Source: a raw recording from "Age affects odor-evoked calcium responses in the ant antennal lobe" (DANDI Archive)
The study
The authors image the antennal lobe of living clonal raider ants (Ooceraea biroi) and ask whether odour coding differs between young, nurse-like workers (about two weeks old) and older, forager-like workers (about two months old). Ants received one of five general odorants, one of two alarm pheromones, or paraffin oil solvent; odours were at 3% or 48%.

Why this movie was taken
It is one of many recordings in that collection and was not chosen for what it shows. A 61-day-old worker was given 48% ethanol, a general odorant, triggered from 2.4 to 7.4 s. GCaMP6s (brighter when calcium rises) is in Orco-positive olfactory sensory axons in the glomeruli. Two-photon, right antennal lobe; up is lateral, right is anterior, though the picture may be rotated or mirrored. Top row: mean of 4 planes 25-70 µm deep; bottom: 85-130 µm. Left: fluorescence. Right: dF/F against the first 3 volumes (dark grey no change, brighter a rise, black a fall). 40 volumes, 1.21 s apart, 0 to 47.18 s; 0.385 µm per pixel. Only 8 of 33 planes are used, so some glomeruli are missed. Frames are aligned in x and y only; depth shifts and bleaching are uncorrected and can change brightness.

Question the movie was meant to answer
Does calcium in the sensory axons change around the ethanol stimulus, and if so where, when and in which direction?

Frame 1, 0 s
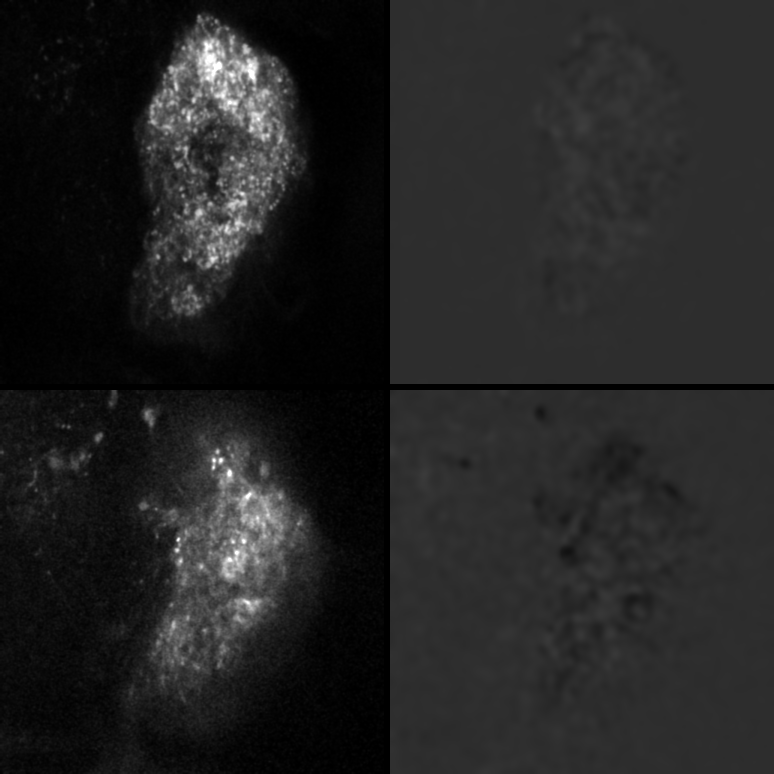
The olfactory sensory axons of this older worker are at rest, before the odour, and their GCaMP6s baseline shows where they end in the antennal lobe. Each sensory neuron sits in the antenna, detects odorants through a receptor paired with the co-receptor Orco, and sends its axon here. In insects generally, axons sharing a receptor converge on one glomerulus, where firing opens presynaptic calcium channels and drives transmitter release onto projection neurons and local interneurons. Clonal raider ants have about 500 glomeruli, so an odour could appear as a sparse spatial pattern of calcium rises.

In the shallow planes, finely speckled axon terminals fill a packed lobe around a dim centre, probably neuropil with few labelled endings. The deeper planes show dimmer, hazier neuropil with scattered bright spots. Brightness here mixes reporter level, axon density and resting calcium, so bright patches are not necessarily active.

The dF/F map is nearly flat in the shallow planes; the small dark patches in the deep planes could be slight tissue movement or settling within the baseline itself, and no glomerulus-like rise stands out. Ethanol at 48% will test which terminals, if any, gain or lose calcium.

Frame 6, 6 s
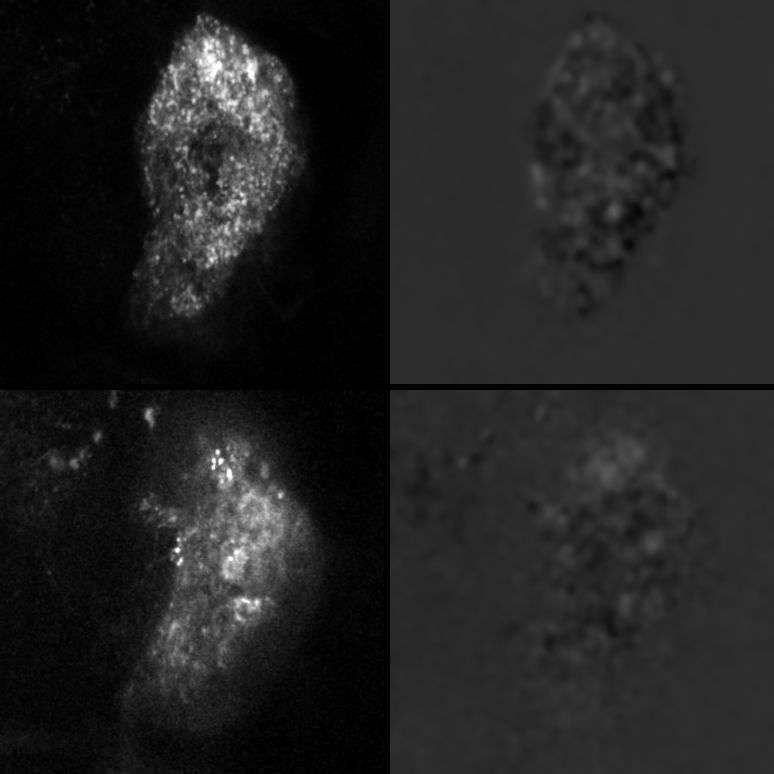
The sensory axons at one end of the deep neuropil, nominally the lateral end, brighten around the start of ethanol, but tissue movement explains the step better than calcium entry. A compact patch about the size of a glomerulus gains roughly 20–25% over the first two volumes in the volume starting at about 2.4 s, holds through 5 s and is slightly weaker at 6 s. Ethanol-activated receptors would drive spikes into these terminals and open their calcium channels. However, a posterior outgrowth of the lobe, a row of bright beads along the posterior edge and a thin stripe on the anterior side jump in the same volume, as expected if the brain shifts in depth. The timing is also early: in this ant's isopropanol trial, the terminals begin to rise only at about 6 s.

The shallow terminals show no clear glomerular response. Their interleaved bright and dark specks appear before the odour, at 1 s, and then strengthen, with dark margins; movement explains this better than widespread inhibition.

The deep lateral patch that was dark at 0 s probably looked low because the third baseline volume already contains this rise, which also makes dF/F understate it.

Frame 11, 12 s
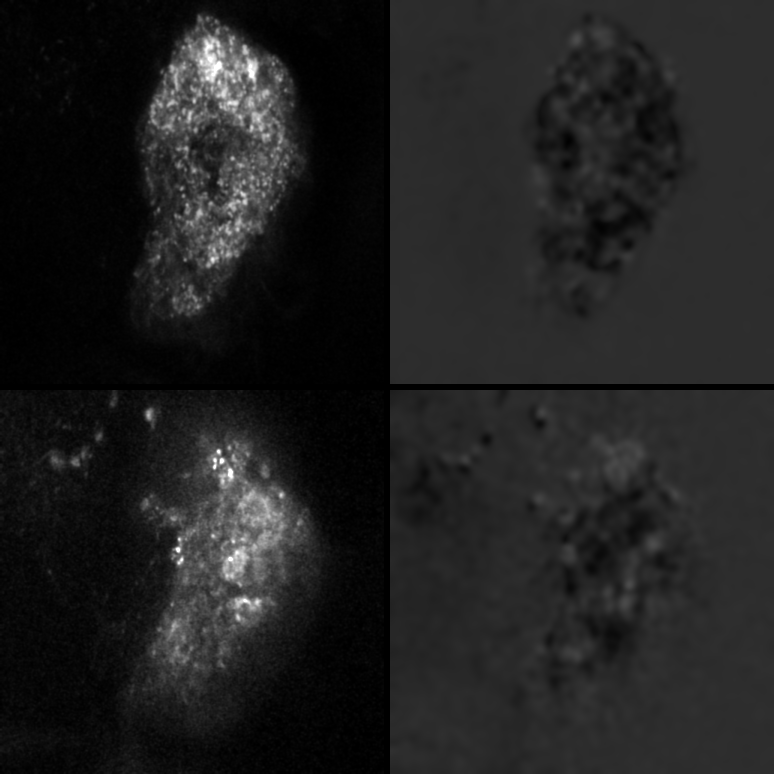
The sensory axons at the lateral end of the deep neuropil dip at 7 s and brighten again at 8–10 s, just after the ethanol pulse ends at 7.4 s. This small second rise is the part of their signal that best fits an odour response. The posterior outgrowth, beads and anterior stripe that stepped up with them do not follow it, and in this ant's other 48% ethanol trial the same cluster is raised at 7–10 s. Lingering ethanol, continued receptor firing or slow calcium clearance could carry such a signal past the odour; in flies, sensory axons can show calcium responses that outlast a 10 s odour (PMC5960692). The rise is only a few per cent, though, and rides on the earlier step, so a response remains possible but unproven. By 12 s the patch is slightly weaker.

Most other terminals lose signal gradually, in both deep and shallow planes, and the loss deepens after the odour has gone. Local interneurons can suppress sensory terminals presynaptically in other insects, but inhibition driven by ethanol would more likely begin during the pulse and then recover. The processes beside the lobe also darken, some with paired bright and dark edges, favouring tissue movement, probably with some bleaching. Smaller bright spots in the deep neuropil, clearest at 7–8 s, weaken or change shape, so they are not secure responses.

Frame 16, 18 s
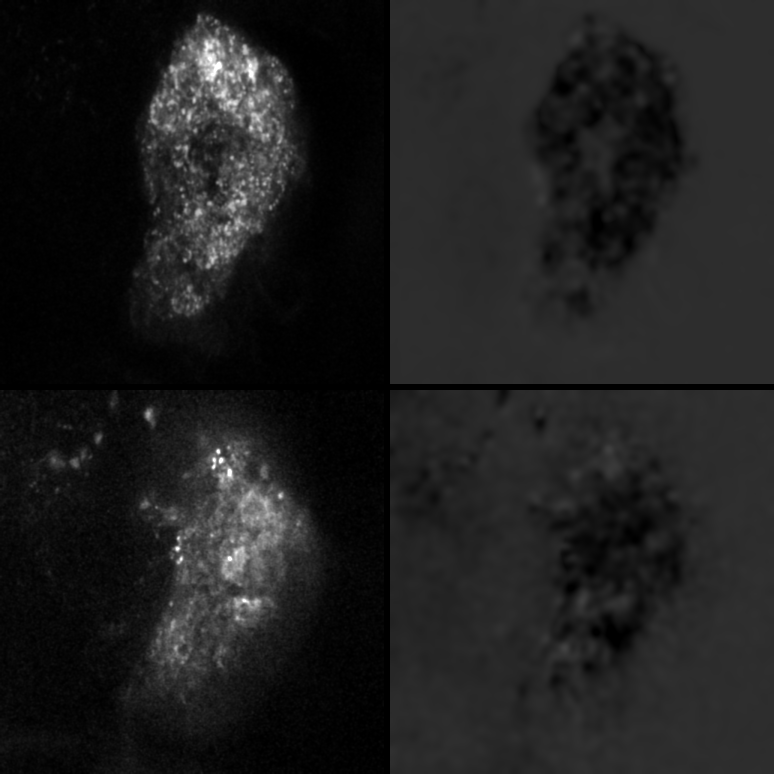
The lateral sensory terminals of the deep neuropil lose most of their modest rise about 6 to 9 s after ethanol ends, but probably not through calcium recovery alone. The patch is still clear at 13 s, drops by 15 s and is weakest at 16 s, when it keeps about 6% of signal over the first two volumes. Slow odour clearance would let calcium return to rest on this schedule. However, the posterior outgrowth, the beads and the anterior stripe fall over the same seconds, so a depth shift or the spreading fluorescence loss explains much of the drop. The patch then regains a few per cent by 17–18 s, with no new odour to drive it.

The other terminals dim further. The shallow loss becomes more continuous, reaching about 17% in the anterior and medial terminals by 18 s but only about 12% in the dim centre and the brightest lateral terminals. The centre's apparent sparing in dF/F is therefore partly the damping of dim tissue. The deep neuropil looks less dark at 15 s, then darkest at 18 s. Loss that grows 10 s after the odour suits bleaching plus tissue drift better than ethanol-driven presynaptic inhibition, although a slow, real fall in resting calcium cannot be excluded.

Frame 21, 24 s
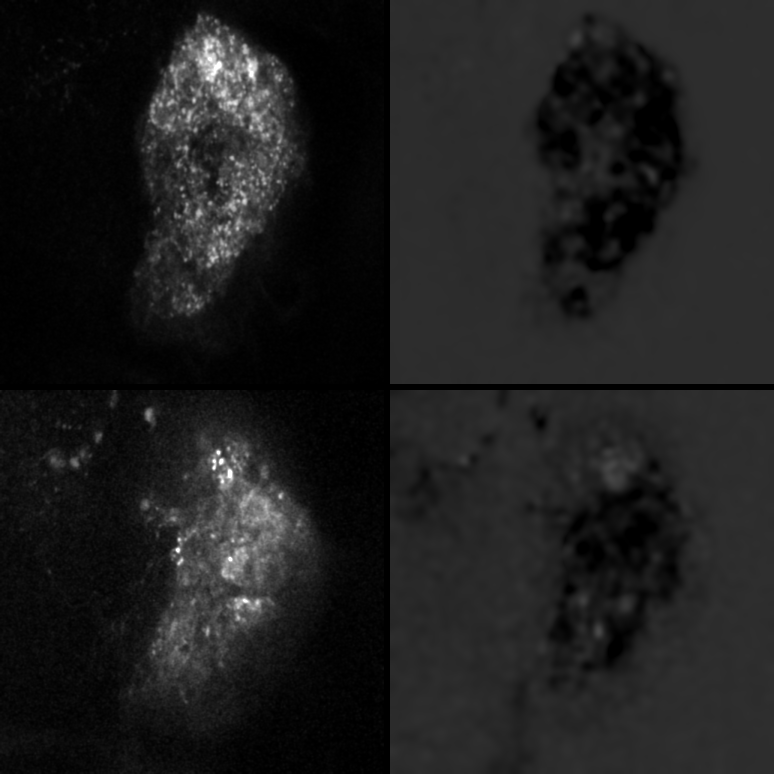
The lateral sensory terminals of the deep neuropil brighten again well after ethanol has ended, so their signal does not follow the odour. Their patch creeps up by 21 s, nearly vanishes at 22 s, peaks at 23 s and is already weaker at 24 s, about 16 s after the pulse. Spontaneous firing of Orco neurons could raise calcium without odour, but repeated depth shifts are more likely: the posterior outgrowth, the beads and the anterior stripe drop at 22 s and recover at 23 s with it.

Movement also fits a second site: terminals around a bright glomerulus-like cluster farther medially rise as a crescent at 19–21 s and collapse by 22 s. Processes beside the lobe also brighten at 19 s, stay up through 23 s and dim at 24 s, so the tissue moves in more than one way.

The shallow terminals keep losing signal, most along the anterior side. The dim centre and bright lateral terminals lose less, and about equally. This uneven, unrecovered decline suits bleaching plus drift, though falling resting calcium remains possible.

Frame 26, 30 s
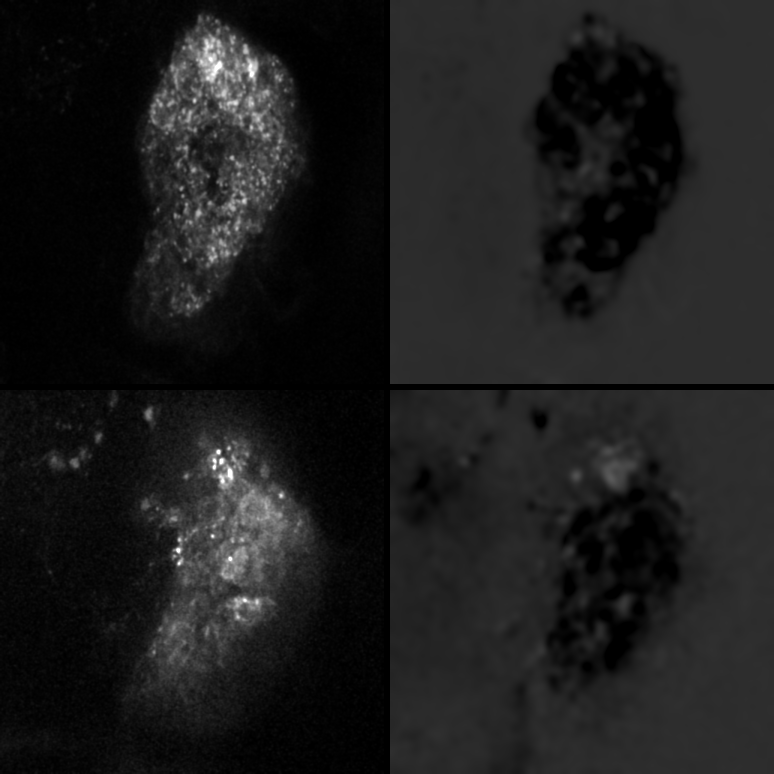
The lateral sensory terminals of the deep neuropil still show no time-lock to ethanol. Their patch stays above baseline throughout, dips slightly at 27–29 s, and by 30 s is brighter than at 24 s, some 22 s after the pulse. Orco neurons firing spontaneously could do this, but so could a depth shift bringing more labelled endings into the sampled planes. A shift fits better: the posterior outgrowth, the beads and the anterior stripe gain signal in the same 30 s volume, and the deep neuropil's overall pattern of axon endings departs further from its pre-odour arrangement than in any earlier volume. The medial glomerulus-like cluster keeps its flat top and ring-like lower part. Bleaching cannot raise the lateral patch.

Most other deep terminals lose further signal, and the small medial spots that were raised at 24 s weaken by 30 s. The shallow loss continues and is deepest in the anterior and medial terminals, at about 26–30%. The dim centre and the brightest lateral terminals have lost only about 16–18%. Such patchy, unrecovered decline suits bleaching plus drift better than delayed presynaptic inhibition, though a slow fall in resting calcium remains possible.

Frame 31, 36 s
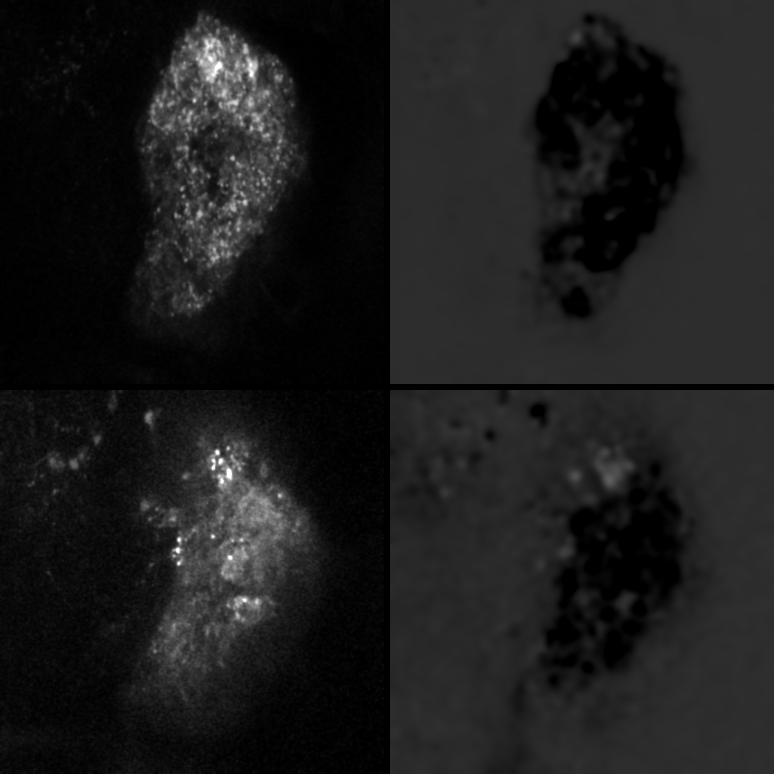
The deep lateral sensory terminals still fluctuate without any link to ethanol, now 23 to 29 s after the pulse. Their patch peaks at 31 s, about 20% above the first two volumes and nearly as high as during the odour, drops at 33 s, recovers only slightly at 34 s and dips again at 35 s. The posterior outgrowth, the beads and the anterior stripe peak and drop with it, as do a small neighbouring spot and a spot near the medial glomerulus-like cluster. A shared cause such as brief tissue movement is therefore likelier than separate glomeruli changing their firing together.

A different shift probably follows. From 34 s, fine processes beside the lobe appear as scattered raised specks where the tissue had been dark, and faint fibres there become easier to see in both depth ranges by 36 s. Meanwhile, the rounded glomerular outline in the lateral half of the deep neuropil blurs slightly, as if cut at another level.

Most terminals inside the lobe lose further signal. In the shallow planes the dim centre and the brightest lateral terminals are down by about a fifth, and the anterior and medial terminals by about a third. With no recovery, bleaching plus drift remains the best explanation, although falling resting calcium could contribute.

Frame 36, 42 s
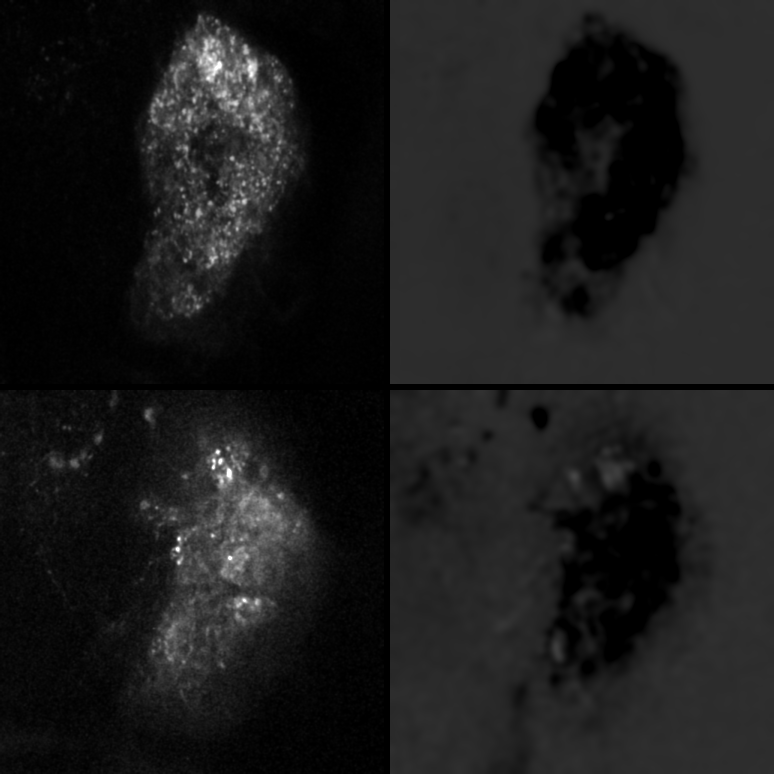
The deep medial sensory terminals brighten at a new site about 34 s after ethanol ends, so the odour is an unlikely cause. A rounded, glomerulus-sized outline near the posterior edge is faint in dF/F at 41 s and clear at 42 s. Spontaneous firing could raise calcium there, but the fluorescence points to a change of depth: a ring of fine bright beads becomes distinct where only hazy neuropil lay at 36 s, rather than a fixed outline brightening in place. Different axon endings are probably entering the sampled planes. The medial glomerulus-like cluster nearby keeps its shape, so any shift is small or uneven across the lobe.

The raised specks beside the lobe are largely gone by 38 s and that tissue darkens, so the shift that raised them was brief or gave way to another.

The lateral patch in dF/F stays raised but fades by 42 s, when the area as a whole is back near its level in the first two volumes. Most other terminals keep losing signal, and the loss in the shallow lobe continues in the centre as well as around it, still favouring bleaching plus drift over delayed inhibition.

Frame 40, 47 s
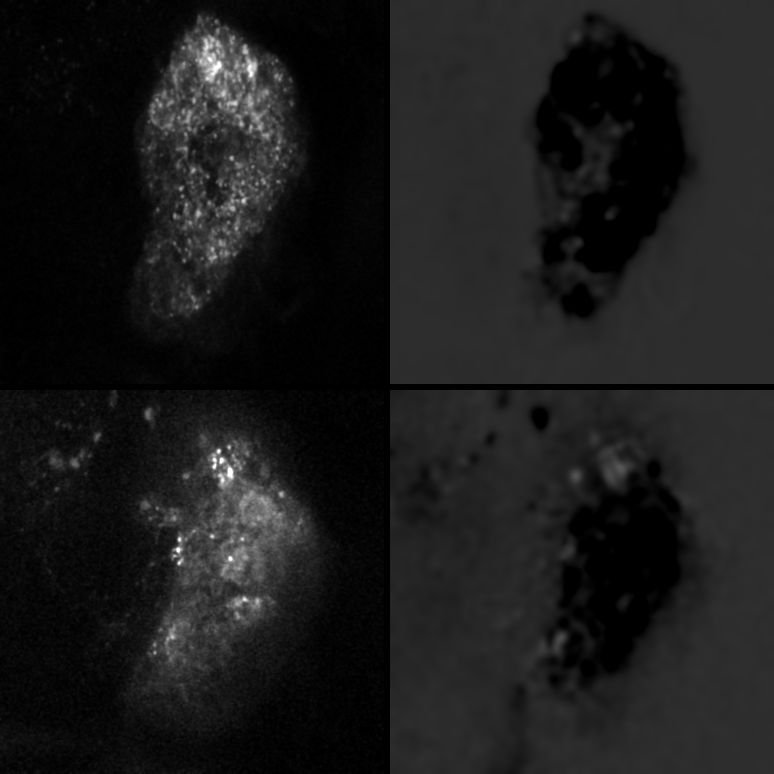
The sensory terminals end the recording without returning to their pre-odour state, about 40 s after ethanol stopped. The deep lateral patch is brighter again at 45 and 47 s, with a dip at 46 s, so its fade at 42 s was another fluctuation. The newer posterior-medial site persists to 46 s, then breaks into a smaller, hooked shape at 47 s, while a small spot farther up the posterior edge rises from 44 s and weakens by the end. Spontaneous calcium entry could contribute, but a rounded glomerular outline in the lateral half also sharpens slightly, favouring a changing depth.

The shallow terminals change little and remain below baseline. By the end the dim centre and the brightest lateral terminals have lost about a quarter of their signal and the anterior and medial terminals about 40%, most simply through bleaching plus drift.

Overall, the lateral patch is the only candidate responder to ethanol. Its early step is shared with the outgrowth, beads and stripe outside it, and only its small rise at 8–10 s departs from them, so a response remains unproven. Neither excitation nor inhibition is secure here, and unsampled glomeruli could still have responded.

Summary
Olfactory sensory neurons in the antenna detect odorants through receptors paired with Orco and send axons to the antennal lobe glomeruli. Spikes there open calcium channels, which drives transmitter release and brightens GCaMP6s. At 0 s the terminals of this older worker rested, densely labelled in the shallow lobe around a dim centre and hazier at depth. In the volume starting at about 2.4 s a compact, glomerulus-sized patch of deep lateral terminals stepped up by roughly 20–25%, together with a posterior outgrowth, a row of beads and a stripe elsewhere on the deep lobe. The patch dipped at 7 s, rose slightly again at 8–10 s without those structures, and had lost most of its rise by 16 s. It then fluctuated with them, peaking at 23 s and, nearly as high as during the odour, at 31 s, with no new odour. A posterior-medial site brightened at 41–42 s as a ring of beads became distinct, probably because other terminals entered the sampled planes. Nearly all remaining terminals lost signal progressively to 47 s without recovery, best explained by bleaching plus drift. Falling resting calcium or slow presynaptic inhibition is possible but less likely.

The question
No secure calcium change follows ethanol here. The deep lateral terminals are the only candidate, and the direction would be a rise. Against a response, their main step begins almost with the trigger, occurs in the same volume as steps in other structures, and is nearly matched at 31 s without odour. In favour, their small second rise at 8–10 s is not shared, and in this ant's other 48% ethanol trial the same cluster rises from about 6 s, peaks at 7–10 s and falls by 12 s, although it too returns later without odour. In this ant's isopropanol trial the deep lobe rises broadly, to about 13% at 10 s. No such lobe-wide rise occurs here: the deep lobe is down 2–5% at 6–12 s. The widespread loss deepens long after the pulse and never recovers, so it is not evidence of inhibition by ethanol. No shallow glomerulus responds clearly, and unsampled glomeruli could have responded.

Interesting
1. The deep lateral terminals fluctuate repeatedly without odour. They could fire spontaneously, but movement is likelier, because the posterior outgrowth, the beads and the anterior stripe rise and fall with them, notably at 22–23 s and 31–33 s. Confidence in a neural cause is low. A calcium-insensitive red reporter in the same axons, solvent trials and full-depth registration would separate the two.

2. The shallow loss is uneven. By the end the anterior and medial terminals have lost about 40% of their signal, but the brightest lateral terminals and the dim centre only about a quarter. The centre looks spared in dF/F largely because dim tissue is damped there. I am fairly confident that it is sparsely labelled, perhaps holding projection neuron or interneuron neurites instead. A tilt or depth drift on top of bleaching could make the loss uneven; a regional fall in resting calcium is less likely. Staining for synapses and Orco axons, plus recordings with no odour, would test this.

3. Coarse, intensely bright spots persist in the lateral cluster and along the posterior edge of the deep neuropil. They could be large varicosities, axon bundles in cross-section, reporter aggregates or autofluorescence. Confidence in any one is low. Imaging unlabelled siblings and electron microscopy of the same region would distinguish them.

